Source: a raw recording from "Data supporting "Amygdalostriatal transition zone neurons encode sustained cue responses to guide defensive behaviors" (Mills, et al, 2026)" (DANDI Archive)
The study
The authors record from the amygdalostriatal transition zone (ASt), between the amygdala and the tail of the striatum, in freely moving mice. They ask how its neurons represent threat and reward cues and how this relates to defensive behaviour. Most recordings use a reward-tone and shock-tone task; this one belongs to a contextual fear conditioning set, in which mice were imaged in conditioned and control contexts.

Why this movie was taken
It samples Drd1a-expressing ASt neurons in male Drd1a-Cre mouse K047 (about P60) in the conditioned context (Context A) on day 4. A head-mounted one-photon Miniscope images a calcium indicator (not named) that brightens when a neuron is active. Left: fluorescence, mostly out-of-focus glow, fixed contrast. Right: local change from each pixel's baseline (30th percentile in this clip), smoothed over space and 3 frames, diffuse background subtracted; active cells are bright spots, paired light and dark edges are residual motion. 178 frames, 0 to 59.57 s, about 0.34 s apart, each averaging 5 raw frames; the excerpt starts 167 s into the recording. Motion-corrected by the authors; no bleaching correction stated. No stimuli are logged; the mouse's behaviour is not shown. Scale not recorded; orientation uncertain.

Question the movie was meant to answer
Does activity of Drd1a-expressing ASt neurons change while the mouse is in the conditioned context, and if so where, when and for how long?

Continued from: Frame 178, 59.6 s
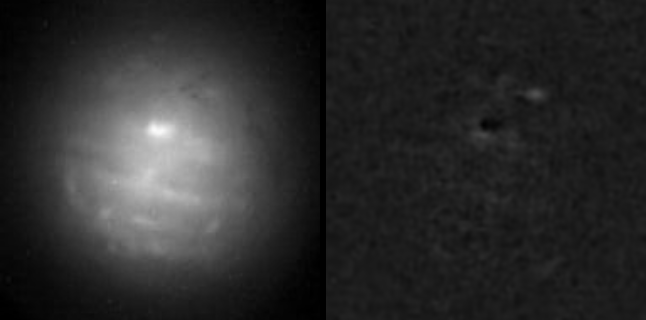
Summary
Drd1a-expressing ASt neurons, probably mostly D1-type projection neurons, appear quiet until driven. Spiking admits calcium, which the indicator reports with a lag. Here resolved cells fired sparsely throughout. Single cells took turns from 0 to 12 s, mostly with transients of one to three seconds. Three neighbours near the upper margin overlapped around 15 s.

The brightest neuron then fired strongly, starting between 17.2 and 17.5 s, as the tissue shifted. Its display stayed saturated until about 24 s, but its unsaturated margin shows calcium peaking near 18 s, halving by about 20 s and nearing baseline by 32 s. Meanwhile a central group fired together at 25.6–25.9 s, several cells overlapped at 28–29 s, and another neuron peaked at 31–32 s with a thin line beside it, probably a neurite.

Firing largely lapsed from about 34 to 46 s, apart from weak activity and one clear lower-flank transient near 40 s. The upper-margin trio overlapped again at 47.8 s, and scattered firing continued to the end.

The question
Partly. Activity clearly changes while the mouse is in the conditioned context, but in individual cells or small groups. The largest change is in the brightest neuron: strong from 17.5 s, still raised at 27.6 s, with a small second rise at 31 s, and not active at 39.0 or 59.6 s. Other responses, at the upper margin, centre and lower flanks, mostly last one to a few seconds; 39.0 s falls in the lull.

The movie does not show that the context caused these changes. A one-minute clip of the same mouse and field in the control context looks similar at the same detection threshold: 43 transients at 20 sites against 44 at 19 here, with about half of the sites shared. Only the large, long response has no counterpart there. Two single minutes cannot establish a context effect, and neither has a behavioural record. Diffuse glow, which varies by a few percent and is subtracted, could hide weak population-wide activity, and displacement obscures some weak signals, as at 42–44 s.

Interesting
1. One neuron's calcium stayed raised for about 15 s. After 24 s it fell with a time constant near 3 s, against roughly one second in most other cells. It could reflect tapering spikes, slow calcium clearance or a different cell type. I am confident it is real activity, but not of its cause. Electrophysiology of identified Drd1a cells, or unsaturated imaging of small and large events in this cell, would separate these.

2. A central group fired together at 10.4, 25.9 and, weakly, 41.4 s. Their overlap exceeds that of time-shifted traces, and the central and flank members also fire together at 12.5 s in the control-context clip, so this may be a small ensemble that does not depend on context. In dorsal striatum, nearby direct-pathway neurons are often co-active, probably through shared excitatory input [PMC12844889]. Confidence is moderate: one deep source scattering light to all three spots could mimic it. The upper-margin trio, which overlapped near 15, 32 and 47.8 s, is weaker, since its pairs correlate little more than chance. Source extraction over the full sessions would test both.

3. The large response began as the tissue shifted. In dorsal striatum, direct-pathway neurons fire more during movement [PMC12844889], so this cell might signal an action, or a change from freezing to moving. The central group's largest event also began with a sideways slip. Confidence is low: there are few coincidences, and the slower 42–44 s shift, which brought no comparable response, was less than half as large. Synchronized video and head accelerometry, with non-calcium-dependent fluorescence as a motion control, would test it.

